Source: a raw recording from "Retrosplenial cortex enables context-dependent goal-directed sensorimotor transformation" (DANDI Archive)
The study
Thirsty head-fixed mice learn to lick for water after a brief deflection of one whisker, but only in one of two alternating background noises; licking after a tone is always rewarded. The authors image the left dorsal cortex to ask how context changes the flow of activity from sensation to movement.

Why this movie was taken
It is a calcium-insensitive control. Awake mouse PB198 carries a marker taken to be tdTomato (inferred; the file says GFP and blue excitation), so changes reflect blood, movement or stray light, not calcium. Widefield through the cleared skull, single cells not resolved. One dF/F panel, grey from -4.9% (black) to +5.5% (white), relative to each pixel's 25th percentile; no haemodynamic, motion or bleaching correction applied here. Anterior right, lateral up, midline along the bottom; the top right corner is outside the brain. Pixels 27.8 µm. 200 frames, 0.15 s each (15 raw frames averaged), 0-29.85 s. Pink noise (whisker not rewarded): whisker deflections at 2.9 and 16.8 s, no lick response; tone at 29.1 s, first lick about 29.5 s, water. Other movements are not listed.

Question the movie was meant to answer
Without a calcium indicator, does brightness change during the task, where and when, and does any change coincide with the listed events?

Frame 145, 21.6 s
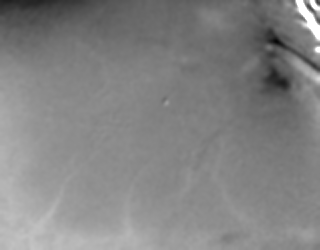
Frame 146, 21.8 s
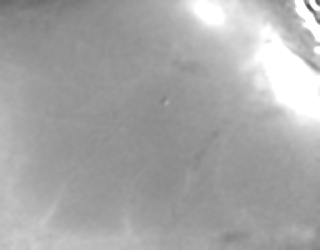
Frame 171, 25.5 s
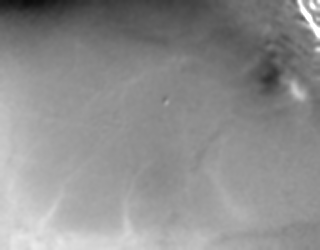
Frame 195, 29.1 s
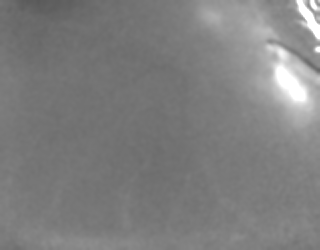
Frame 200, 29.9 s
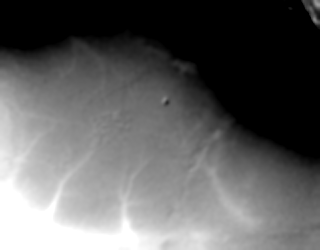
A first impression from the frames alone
Three near-identical wide disturbances, only the last with a listed lick. Seen: around 20.6-21.3, 24.0-24.6 and 29.4-29.9 s, darkness runs along the lateral margin and across frontolateral cortex. The posteromedial margin brightens, veins pale, and the mid-cortical bright-dark pair reappears with matching polarity near the peaks. Only the third follows a tone and accompanies licking. Inference: the mouse repeats one motor act, possibly spontaneous licking, chewing or a postural push. If so, widefield edge light acts as an unintended detector of unlisted orofacial behaviour. The task may also wait for a quiet period before the tone, which would explain why the tone falls in the calmest late stretch; the background does not say this.

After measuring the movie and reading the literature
Movement-like brightness pattern, not specific to licking
In a mouse with no activity sensor, a similar large dark-and-bright pattern crossed the cortex three times, only once with a listed lick; it also came with both listed licks of a second control mouse, but similar patterns occurred in trials without a recorded lick, so it probably marks vigorous movement and cannot show that the mouse licked.

The test that would settle whether this mouse licked at 20.6 and 24.3 s, face video or a lick trace, could not be run. A test that could be run came out against lick-specificity: a lick-free trial of the same mouse contains a similar map, at up to r = 0.89.

The marker is recorded as calcium-insensitive, so these large changes should reflect movement, blood or light. Three wide disturbances are real: only 3 runs in 200 frames darken both lateral margin and tongue/jaw cortex, and unclipped pixels agree at 0.97-0.99. 'Near-identical' is too strong. Whole maps share one baseline offset, which inflates agreement. On change maps, the second and third events agree at 0.98, but the first at only 0.80-0.84, against up to 0.80 for unrelated changes; it also builds more slowly. Veins pale in all three. The small bright-dark pair matches at onset, then reverses in two events while the field stays dark, so one rigid shift cannot make the whole pattern.

Does it mark licking? At 3 of 3 listed licks in control movies, one here and two in PB197, it appears, beginning before the first detected lick. That suits early jaw or body movement. But in PB198's laser movie similar maps occur before trial start, where the rule demands no licks, and again in the response window without a lick. PB195 shows a partial version after a tone with no recorded lick. A GCaMP mouse shows none at 2 licks. The pattern therefore often accompanies licking without being specific to it. The two unlisted events here may be licks, but posture, startle or grooming are at least as likely.

The mechanism is untested. Fast onset argues against ordinary vessel dilation alone; the reversing pair shows displacement; vein paling suggests a blood contribution. Edge light alone is not shown. Averaging and a fixed offset cannot create these events, but clipping hides their true size.

The paper confirms a no-lick rule of 2-5 s before each trial, which partly explains the calm before the tone. By caption it shows controls as averages; I found no account of these single-trial disturbances. The nearest paper I opened, PMC12119086, already names licking and chewing as strong drivers of brain movement. What is left is one more example, with its particular map: a caution for single-trial widefield imaging, not a lick detector.

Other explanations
1) Non-lick movement (posture, startle, grooming) causes A and B: about 50%, now ahead of licking; supported by patterns without recorded licks. 2) Rigid shift of an unevenly lit image alone: about 10%; the pair reverses while the dark field stays in 2 events. A contribution is likely. 3) Blood-volume change alone: under 10%; onset within 0.15-0.3 s is too fast for ordinary dilation (established knowledge), though vein paling suggests a contribution. 4) Light or moving tissue at the anterolateral rim alone: about 15%; that rim flickers throughout, but posteromedial brightening and vein paling occur with it. 5) Display, averaging or excerpting: under 3% as the source of the events. A fixed 25th-percentile offset cannot create changes in time, and 15-frame averaging can only blur them. It can, however, inflate resemblance between whole maps, since all share one offset; change maps avoid this and weaken A. Clipping hides peak amplitudes and inflates all-pixel correlations. The clip's end cuts C short. 6) Neural activity: excluded if the marker is calcium-insensitive as recorded; the file names GFP and the line is inferred.

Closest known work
Nearest: PMC12119086 (opened in passages). Same: activity-independent fluorescence changes with behaviour, and its discussion names licking, chewing and other masseter movements among the strongest drivers of brain movement. Differs: mainly two-photon, about 1% locomotion responses, no lick map. Left as new: only this particular map and its repetition in single trials. PMC8285666 (opened in passages): tdTomato widefield controls in a whisker-lick task, small intrinsic signals, trial averages. PMC7332290 (opened in passages): home-cage widefield with licking and movement correction, GCaMP. PMC10838283 and PMC3797395 (not opened): PV-Cre specificity.

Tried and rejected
My first version said the same mouse's lick-free movies held no convincing copy; wrong. The double-threshold test had required both regions near the display floor (-1.3%); the map test finds 17 frames in the laser movie. Positive control: the main movie clipped to -1.4/4.6 or -1.3/4.7 still yields all three events, so clipping does not blind the map test. With the template clipped likewise, the laser movie keeps 8 frames and the other PB198 movie 0. Laser-movie amplitudes cannot be compared, being clipped. The double threshold in PB195 selected only late frames unlike the map (r below 0.2). Pair displacement as sole cause: rejected (correlation with dark area 0.36). Long inter-trial interval as proof of licking: rejected. Literature searches gave no closer case.

